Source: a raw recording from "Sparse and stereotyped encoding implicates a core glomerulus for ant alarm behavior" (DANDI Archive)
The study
The authors image odour-evoked calcium signals in the antennal lobe, the brain's first smell centre, of living clonal raider ants (Ooceraea biroi). They ask how alarm pheromones are represented across glomeruli and how alike this is between individuals. The collection covers alarm pheromones, general odorants and a paraffin oil control; nobody chose this recording for what it shows, so it may be uneventful.

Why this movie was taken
It is one general odorant trial, 48% ethanol given from 2.3 to 7.3 s. The ant is a 55-day-old worker with GCaMP6s in olfactory sensory neurons (ObirOrco-QF2, 15xQUAS-GCaMP6s; also ie1-DsRed); a glomerulus brightens as calcium rises in their axons. Right antennal lobe; up is lateral and right anterior, though the picture may be rotated or mirrored. Left: fluorescence, dim planes brightened. Right: largest rise over the first two volumes, black 0% or less to white +150%; falls are not shown, and movement or depth drift can cause speckle, patches or bright edges. Each frame is a maximum projection of 8 of 33 planes (35-140 µm deep, 15 µm apart), so depth is lost. Sideways movement was corrected, bleaching was not. 40 frames, about 1.2 s apart, 0-47.18 s; 0.385 µm per pixel.

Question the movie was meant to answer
Does fluorescence in the antennal lobe change around the ethanol stimulus and, if so, where and when?

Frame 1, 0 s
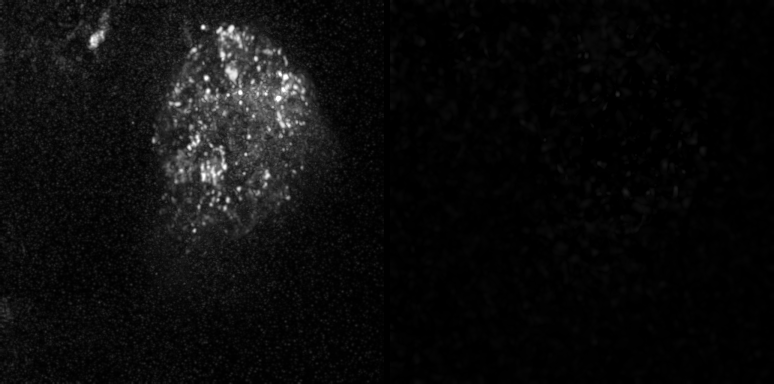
The olfactory sensory neurons of this worker are at rest, about two seconds before ethanol reaches the antenna. Their cell bodies lie in the antenna, outside the view; what glows here is mainly their axon terminals, packed into the rounded antennal lobe. From other work, clonal raider ants have roughly 500 glomeruli, and neurons sharing an odorant receptor generally converge on the same one. An odorant opens receptor–Orco channels, spikes travel to the terminals, and calcium enters through voltage-gated channels to drive transmitter release onto projection neurons and local interneurons. GCaMP6s reports that presynaptic calcium, lagging and outlasting it somewhat; the postsynaptic cells are unlabelled.

The trial asks which glomeruli ethanol recruits, and for how long. The lobe already shows a diffuse glow with many bright puncta, consistent with resting GCaMP6s in terminals. The puncta may be axonal swellings, reporter accumulations or autofluorescent granules, so brightness alone does not mean activity. Glomerular borders are hard to trace because several depths are overlaid. The change map holds only faint, scattered specks with no glomerulus-sized patch, but this volume belongs to its own baseline, so near-zero change is expected and does not rule out steady spontaneous firing.

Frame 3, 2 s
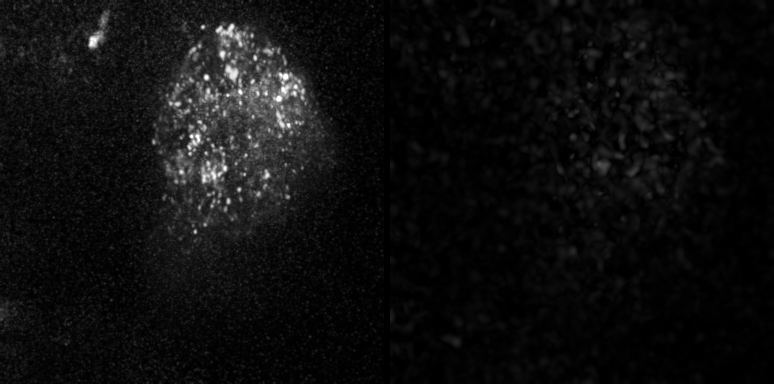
The sensory terminals show no convincing odour response yet. This volume starts at about 2.4 s, just as ethanol is switched on, so vapour still had to reach the antenna, open receptors and send spikes to the lobe, and GCaMP6s then needs time to brighten. At most, the planes scanned last could contain the start of a response.

The puncta keep their pattern, which fits a stable set of axon swellings or reporter deposits rather than newly active terminals. Weak rises are now scattered across the lobe, with a slightly stronger patch, perhaps close to glomerulus size, near its centre. This is the first volume outside the baseline, so some extra speckle is expected from noise alone, and a slight depth shift could add more. Spontaneous firing or early ethanol input remains possible. A real response should strengthen in the same place over the next volumes, whereas noise should move around.

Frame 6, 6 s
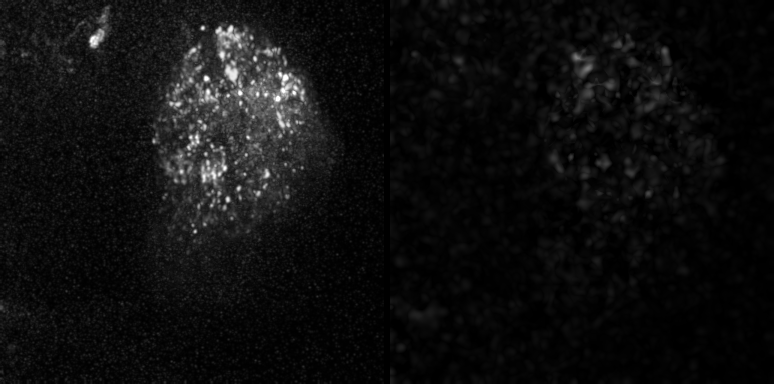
The sensory terminals have now been under ethanol for nearly four seconds, and those near the nominally lateral edge of the lobe start a local calcium rise. A cluster about 9 µm across goes from near baseline at 5 s to roughly +35% on the change map at 6 s, and a fainter patch just medial to it rises as well. Neurons whose receptors bind ethanol would produce this: receptor–Orco channels open, spikes reach the terminals and calcium enters. The puncta keep their pattern between 5 and 6 s, both here and across the lobe, so a shift of the brain in depth explains this rise poorly.

The start looks late for sensory neurons, but vapour has to travel from the vial. In a related study from the same laboratory, responses were typically not detected in the first five volumes (PMC11265976). Elsewhere no glomerulus brightens strongly. The central patch noted at 2 s fades by 4 s, a stronger spot appears beside it at 5 s, and only a faint patch is back at 6 s, so it behaves more like noise. Persistence at the lateral site, then decay after 7.3 s, would favour an odour response.

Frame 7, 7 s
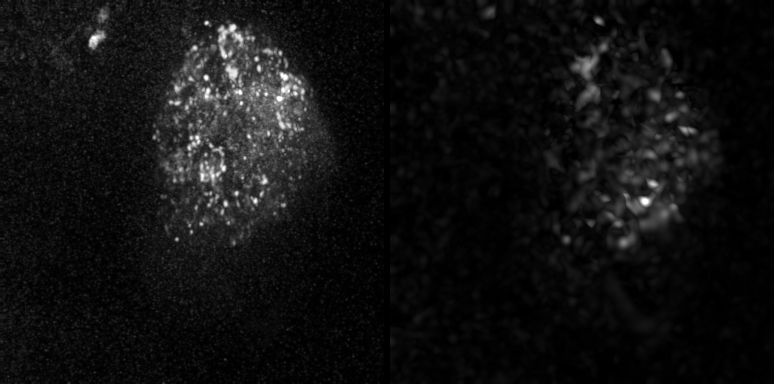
The sensory terminals' apparent calcium signal now rises across much of the lobe just as ethanol is switched off, but two processes are mixed. The lateral cluster strengthens to about +50%, and the patch just medial to it to about +35%. Both began at 6 s, before the resting pattern changed, so ethanol-driven calcium entry remains a good explanation for them.

The new rises through the anterior and medial parts are different. The strongest is a small spot near the medial edge that roughly doubles within one volume, beside a broader, dimmer patch. At the same moment the resting pattern along the medial side is almost replaced: new puncta appear there, and some puncta more centrally form a clearer ring, perhaps around one glomerulus. The pattern near the lateral cluster changes much less. Calcium entry should brighten terminals in place, whereas here different tissue has moved into the planes, so the medial rises are probably displacement in depth, strongest on that side. Some of the added lateral brightness could also come from this shift.

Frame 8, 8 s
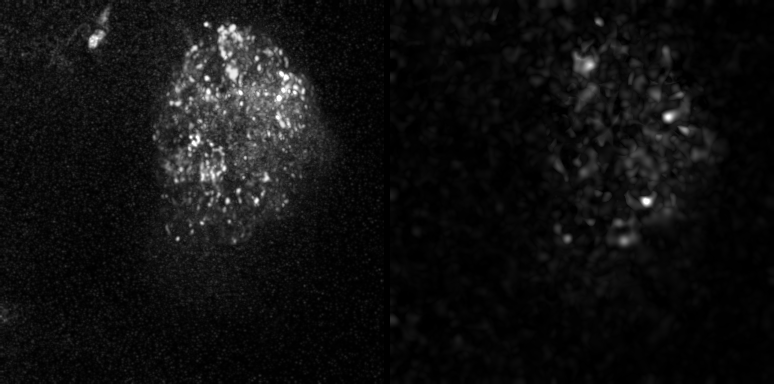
The sensory axons at the lateral cluster carry their strongest signal in the volume starting about a second after ethanol ends, near +57%, while the patch just medial to it begins to dim. A rise that begins during the odour, builds for a few seconds and peaks near its end fits ethanol-driven calcium entry. In another ethanol trial from this ant the same two sites also rise during the odour, and the cluster peaks at the same time; neither responds in a paraffin oil trial.

The other rises are less certain. The small medial spot persists while the broad medial patch dims, and the resting pattern there has only partly returned, so bright swellings or granules are probably still displaced into the sampled planes. An anterior spot, only modest at 7 s, doubles to about +80%. It could be a late calcium rise, but it is only about 4 µm wide, the size of a single punctum, and smaller than I would expect for a whole glomerulus, in which many axons sharing a receptor should brighten together. It also arrives while the brain is still settling.

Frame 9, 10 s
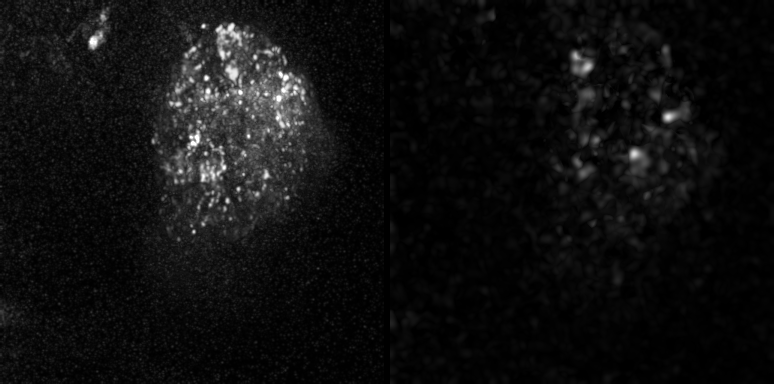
The sensory terminals of the lateral cluster hold most of their calcium rise about two seconds after ethanol ends, while the brain settles back from its shift in depth. The cluster stays near +54% as the resting pattern largely returns to its starting form. Displacement should have faded with that return, so lasting calcium in ethanol-sensitive terminals is now the better reading there, and the patch just medial to it also persists.

The strong medial spot does the opposite: it is almost gone within one volume, which is fast for calcium clearance reported by GCaMP6s. Neighbouring medial rises fade and several puncta along that margin disappear with them, so a temporary displacement of bright swellings explains that side. The anterior spot dims slightly in place, so residual calcium in a few terminals remains possible. Near the lobe centre, a diffuse rise gains a bright core within a roughly glomerulus-sized patch. It could be a delayed response, spontaneous activity in converging axons, or tissue not yet back at its starting depth.

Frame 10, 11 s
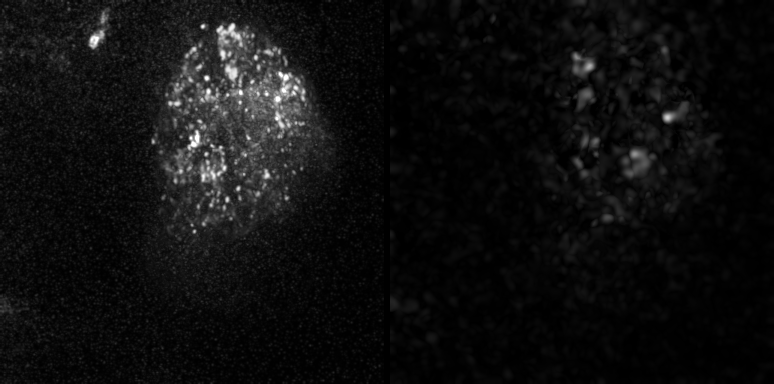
The sensory terminals begin to lose their lateral calcium signal nearly four seconds after ethanol ends. The lateral cluster keeps its shape and falls from about +54% to +44%, as expected if firing is declining and calcium is being cleared. The resting puncta barely change, so the brain moved little over this interval.

The central patch changes most: its bright core dims while the rise around it becomes broader and more even, about the size of a glomerulus. Converging axons sharing calcium entry could produce this more readily than they could the punctum-sized spots. It strengthened only after the odour stopped, so it may be a slow or offset response, or spontaneous activity. In fruit flies, some glomeruli do respond mainly after an odour ends (PMC5960692).

The anterior spot stays compact beside its fainter extension. Such repeatable shapes argue against random noise, but slowly clearing calcium and a small lasting offset in depth would both preserve them. A faint new rise near the medial end of the lobe is too weak to interpret.

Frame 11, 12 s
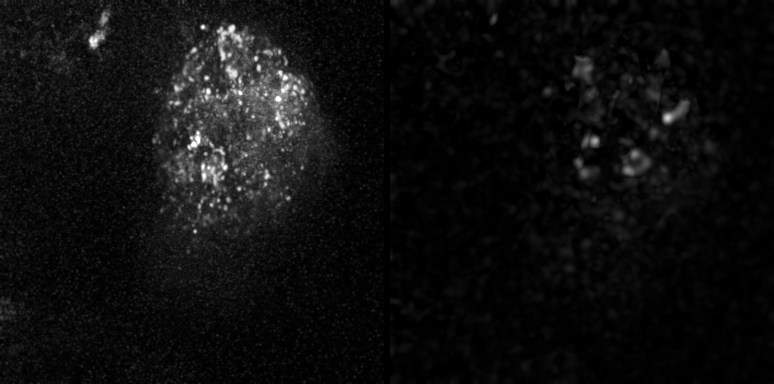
The sensory terminals keep several local rises about five seconds after ethanol ends, but these change at different rates. The lateral cluster loses its bright cores and falls to about +28%, and the patch just medial to it almost halves. Both are declining after the odour, as calcium clearance would predict, although noise makes single volumes uneven. The anterior spot holds and its extension becomes a more continuous streak; glomeruli can differ in their kinetics, so this does not argue against ethanol input laterally.

The central patch becomes ring-like, with two brighter points around a dimmer middle. In honeybees and some other insects, sensory axons end mainly in the outer layer of each glomerulus, so this could be calcium in the rim of one glomerulus. It could equally be a few swellings moving into the sampled planes. A pair of posterior rises strengthens beside the brightest resting puncta, where calcium entry or a slight shift would both produce large apparent changes. The faint medial rise at 11 s has gone, consistent with noise.

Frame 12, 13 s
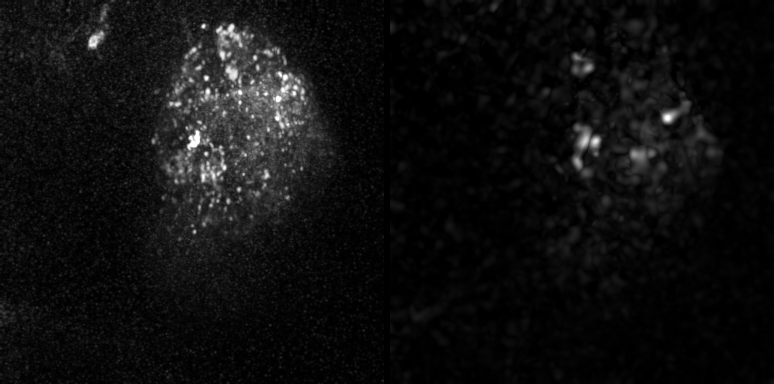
The sensory terminals in the posterior lobe now brighten abruptly, about six seconds after ethanol ends. The posterior rises join into a curved streak with a separate spot beside it, reaching roughly +45% and +70%. The bright resting puncta there brighten and merge while most of their neighbours keep their arrangement, so calcium entering a few axons is at least as likely as another shift in depth. A direct ethanol response is unlikely: the site stayed weak throughout the odour, and it also brightens, later and more slowly, in a paraffin oil trial from this ant.

The lateral cluster rebounds to about +37% with two cores. The lobe as a whole brightens slightly in this volume, so a small common change may contribute. The central ring closes within one volume into a compact patch, so a glomerular rim is now less certain there. The anterior spot reaches its maximum, about +90%, in exactly the same place as its extension thins, so spontaneous or slow activity in a few terminals remains possible. A faint rise along the anterior margin is new and too weak to read.

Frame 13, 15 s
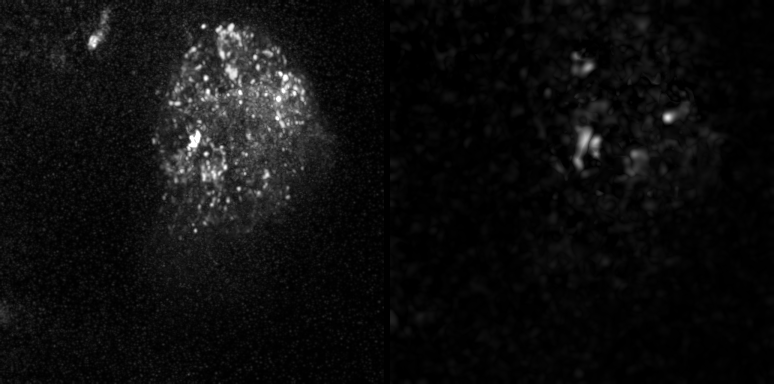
The sensory terminals add no new rise about seven seconds after ethanol ends. The posterior curved streak keeps almost the same shape and strength and the spot beside it dims modestly, while the resting puncta there barely change. A single brief calcium rise might have decayed more over this interval, so continued firing in those terminals or bright swellings held at a slightly different depth could both explain the hold.

The lateral cluster keeps its pattern and dims slightly, to about +32%, continuing the slow decline that followed the odour. The anterior spot stays compact and fixed but dims a little as its extension fades, which would suit calcium clearing from a few terminals. The central patch dims and reshapes again, giving little support to steady activity in one glomerulus. The faint rise along the anterior margin mostly disappears, consistent with noise or movement.

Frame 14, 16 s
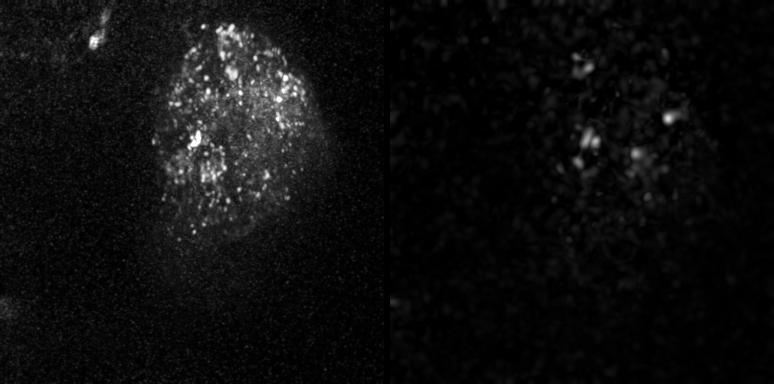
The sensory terminals continue to quieten almost nine seconds after ethanol ends. The lateral cluster dims slightly, to about +28%, and has now lost about half of its peak. Such a gradual one-way decline suits terminals whose firing outlasts the odour for some seconds while calcium is pumped out, better than a brain resting at a new depth.

The posterior streak shortens and breaks, leaving a shorter streak, its neighbouring spot and a separate spot medially. The puncta there keep their pattern, so uneven calcium clearance among terminals can explain this, though the site gave no response during the odour. The central patch regains a compact bright core exactly where its brightest point lay at 15 s, while the tissue around it dims. Renewed firing in a few terminals could produce that, but a whole glomerulus should brighten more evenly. The anterior spot largely holds, which fits continuing local activity or a small lasting offset better than decay after one brief input.

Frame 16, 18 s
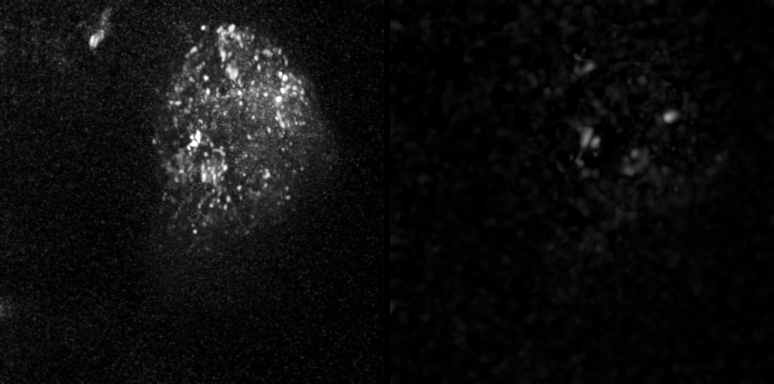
The sensory terminals' remaining rises mostly weaken in place nearly eleven seconds after ethanol ends. The lateral cluster keeps its outline but falls to about +18%, a third of its peak, and the anterior spot stays compact while losing most of its extension. Calcium clearing from terminals would do this; bleaching or slow drift in depth could add to it, but the resting puncta hold their pattern.

The central patch behaves differently: its bright core fades over two volumes and a broken ring reappears, much like the one at 12 s. Its return suggests a real arrangement of terminals or swellings, perhaps the rim of one glomerulus. Its total signal is nevertheless falling, so the change of shape need not mean new calcium entry.

The posterior streak broadens, then narrows again beside its persistent neighbour, both weaker than at 15 s, while the spot medial to them fades. This looks like slow loss of calcium from a few terminals, or slow return of bright swellings from a slight offset.

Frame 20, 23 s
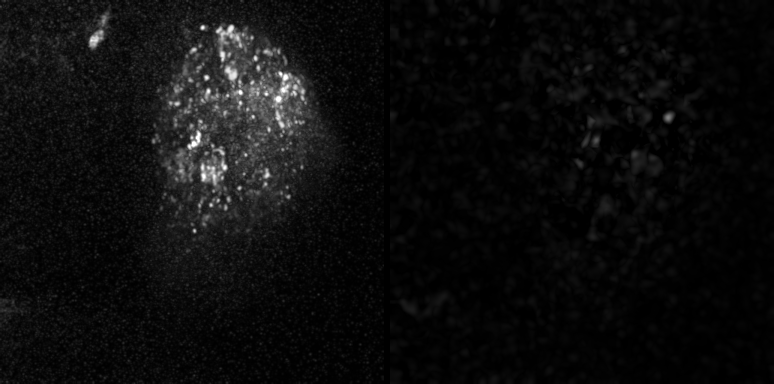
The sensory terminals return toward baseline by nearly sixteen seconds after ethanol ends. The lateral cluster, my candidate ethanol response, fades to a trace. Its decline since 8 s is smooth, with a time constant of about seven seconds. That is longer than GCaMP6s needs to report the end of brief firing, so these neurons probably kept firing at a falling rate, perhaps because ethanol lingered at the antenna. In fruit flies, calcium in sensory axons can also outlast the odour (PMC5960692). The resting puncta barely change through this interval, so a return in depth explains it less well, though slow bleaching lowers the whole lobe a little.

The posterior streak and its neighbour shrink steadily to slivers. The anterior spot is the most durable: it stays compact and dims mainly after 20 s. The central patch weakens overall while its shape fluctuates, from a ring at 19 s to a bright core at 21 s and then two dim neighbouring patches. Brief spontaneous firing could add to this, but so could noise in a weak signal.

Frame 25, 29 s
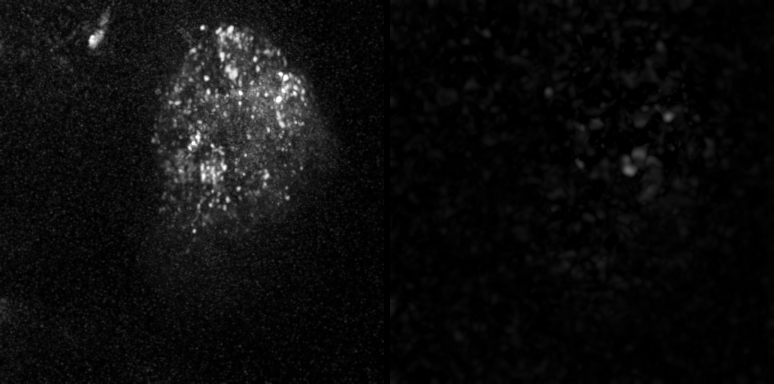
The sensory terminals show no delayed ethanol response up to almost 22 s after the odour ends, but the central patch rises again while most other sites stay near baseline. It nearly disappears at 25 s, returns in a lobed form at 27 s and by 29 s has two brighter lobes with a dim curved extension medially. Its repeated return over a roughly glomerulus-sized area would suit intermittent spontaneous firing in converging axons, although a whole glomerulus should keep a steadier shape.

The resting puncta keep their pattern throughout, so nothing points to a marked depth shift behind this rise; a very slight one or noise could still reshape so weak a signal. The posterior streak is lost by 25 s, completing its decline, and the specks there at 28 s do not last. The lateral cluster stays at baseline. The anterior spot fluctuates in place without decaying steadily, arguing against slow clearance of ethanol-evoked calcium there.

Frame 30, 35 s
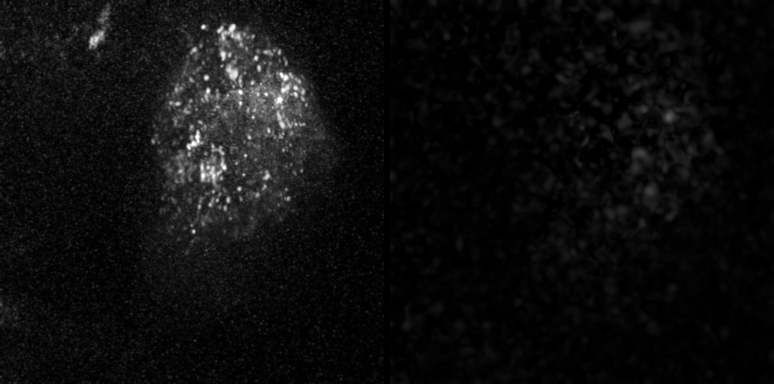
The sensory terminals show no odour response up to almost 28 s after ethanol ends, and the central rise fades without ever filling a stable glomerular outline. Its two lobes dim into a broken ring at 30 s, with the curved extension forming a second faint loop medially; one weak core remains at 31 s, and little stands out by 34 s. Calcium clearance after spontaneous firing could give this decline over several seconds, although the changing shape leaves noise in a weak signal possible.

At 35 s two dim patches return there, the anterior spot recovers from its low at 33 s, and weak rises spread across the anterior half of the lobe. Unrelated glomeruli would rarely change together without a stimulus. The whole lobe brightens by about 2% in this volume while the puncta keep their pattern, so a slight common change, from a very small shift in depth or in collected light, is likelier than calcium entering many glomeruli at once.

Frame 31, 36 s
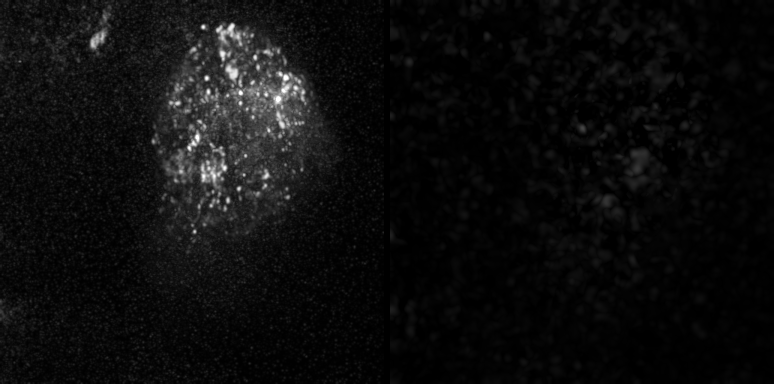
The sensory terminals show no odour-locked response about 29 s after ethanol ends, and the scattered rises seen at 35 s do not last even one more volume. The anterior spot, until now the most durable site, drops almost to baseline, and most of the weak rises around it fade too. GCaMP6s usually takes longer than about a second to lose its signal, so calcium clearance alone explains this poorly. A small return in depth or noise in weak signals is likelier, although the resting puncta keep almost the same pattern, so any shift must be slight.

The more lateral of the two central patches stays in place and broadens, while the other is replaced by faint patches more medially and posteriorly. Spontaneous firing in converging axons could sustain the first, but its rise is weak. A new posterior speck lies near bright resting puncta, where slight movement readily produces false rises.

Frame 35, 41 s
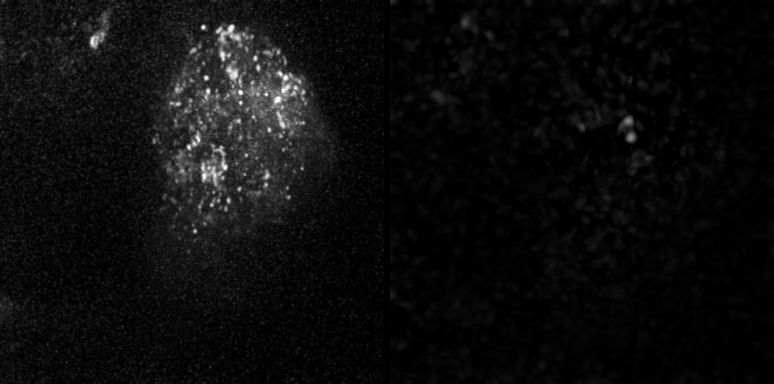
The sensory terminals produce one new, compact rise about 33 s after ethanol ends, too late for an odour response. It is absent at 39 s, appears within one volume at 40 s as two adjoining spots just lateral to the central patch, at about +28%, and at 41 s holds its place and strengthens slightly while the posterior spot of the area remains only a weak speck. A burst of spontaneous spikes in a few converging axons could cause this: GCaMP6s rises quickly and fades slowly, and two volumes in place make noise unlikely. Yet it spans only part of a likely glomerulus.

The neighbouring puncta show no abrupt rearrangement when it appears, unlike at 7 s, so a large depth shift is unlikely. A slight local one cannot be excluded, and the diffuse glow of the lobe is a few percent weaker by 41 s. The central patch nearly vanishes at 38 s, returns hook-shaped at 39 s and fades again, so the steadier rise I suggested at 36 s did not last.

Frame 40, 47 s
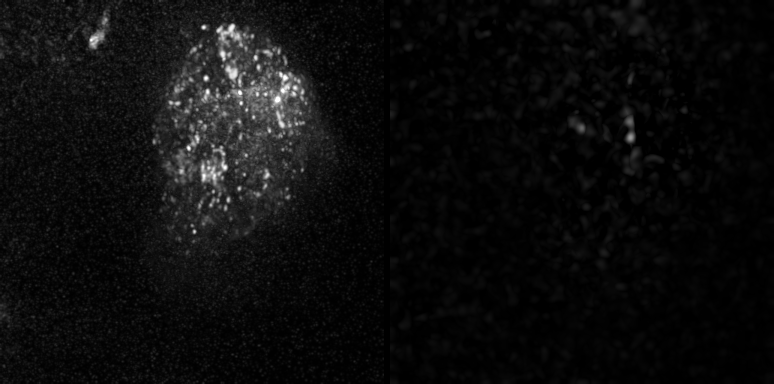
The sensory terminals end the trial, about 40 s after ethanol stops, with one slowly fading local rise. The paired spots lateral to the central patch peak near 42 s at about +54%, then dim and narrow in place, remaining near +30% at 47 s. Spontaneous firing in a few converging axons could produce this, but lasting seven seconds would probably need repeated spikes. Bright swellings held at a slightly different depth could look similar, although the surrounding puncta do not rearrange. The posterior speck strengthens modestly from 45 s, while the central patch returns only as faint, changing curves.

Over the whole recording, the lateral cluster is the best ethanol response: it rose at 6 s while the resting pattern was stable, peaked near 8 s, and decayed to a trace by 23 s, never to return. The patch just medial to it did much the same, more weakly. Ethanol therefore probably drives a small set of these neurons. Other small responses could hide in the movement at 7-8 s, glomeruli between the displayed planes could be missed, and calcium falls are not displayed.

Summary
Clonal raider ant olfactory sensory neurons detect odorants in the antenna, and their spikes admit calcium at axon terminals in antennal lobe glomeruli, driving transmitter release. GCaMP6s reports that presynaptic calcium. Here, about 3.7 s into ethanol (2.3-7.3 s), terminals in a cluster near the lateral edge of the lobe brighten at 6 s while the resting pattern is still stable. They peak near +57% at 8 s and decay with a time constant of about seven seconds to a trace by 23 s; a weaker patch just medial to them follows a similar course. At 7-8 s medial and central puncta are abruptly rearranged, so the brain moved in depth, and the strong medial rises vanish with its return by 10 s. A posterior streak brightens at 13-15 s and is lost by 25 s; an anterior spot appears at 7-8 s and fluctuates until 36 s; a central patch is strongest at 10-13 s and returns weakly. Paired spots appear lateral to it at 40 s, peak near 42 s and partly fade by 47 s.

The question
Yes, probably: fluorescence changes with ethanol at the lateral edge of the lobe. The lateral cluster and the patch medial to it rise at 6 s, are strongest at 7-10 s and decay after the odour. In a second ethanol trial from the same ant, these are the two sites that rise most consistently with this trial, on a similar time course; neither does so in a paraffin oil trial. The first volumes (2-5 s) show no convincing response, and part of that delay may be odour delivery. The medial rises at 7-8 s are best explained by movement. The posterior site brightens too late, and also brightens with paraffin oil, so it is not specific to ethanol. The anterior and central sites remain ambiguous. Two trials from one ant cannot exclude smaller responses, suppression, or activity in planes not displayed.

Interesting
1. Calcium at the lateral sites outlasts the odour by more than ten seconds. Ethanol may linger at the antenna, or these neurons may keep firing. In fruit flies, sensory axon calcium can also outlast the odour (PMC5960692). Confidence that the lateral response is real is fairly high; its cause is unknown. Measuring vapour at the antenna and varying pulse length would separate the two.

2. The brain shifts around ethanol offset (7-8 s), most on the medial side. The ant may be reacting to ethanol or to the change in airflow. The second ethanol trial shows no such abrupt shift, while the paraffin oil trial shows a smaller disturbance at 8-10 s, so this is not specific to ethanol. Confidence in the shift is high, in its cause low. Repeated air, oil and ethanol trials with motion tracking would test it.

3. The posterior streak and the paired spots at 40-47 s rise without a stimulus and without a comparable rearrangement of puncta. These could be spontaneous bursts in converging axons; spontaneous calcium transients are known in developing sensory neurons of this ant (PMC13733831). Confidence is low, since slight depth shifts remain possible. A calcium-insensitive reference in the same axons and antennal silencing would tell.

4. Resting puncta are intensely bright and largely persistent. They could be axonal swellings, reporter deposits or autofluorescent granules in this 55-day-old worker. I am confident they persist but not what they are. Spectral imaging, unlabelled and young controls, and synaptic staining would tell.

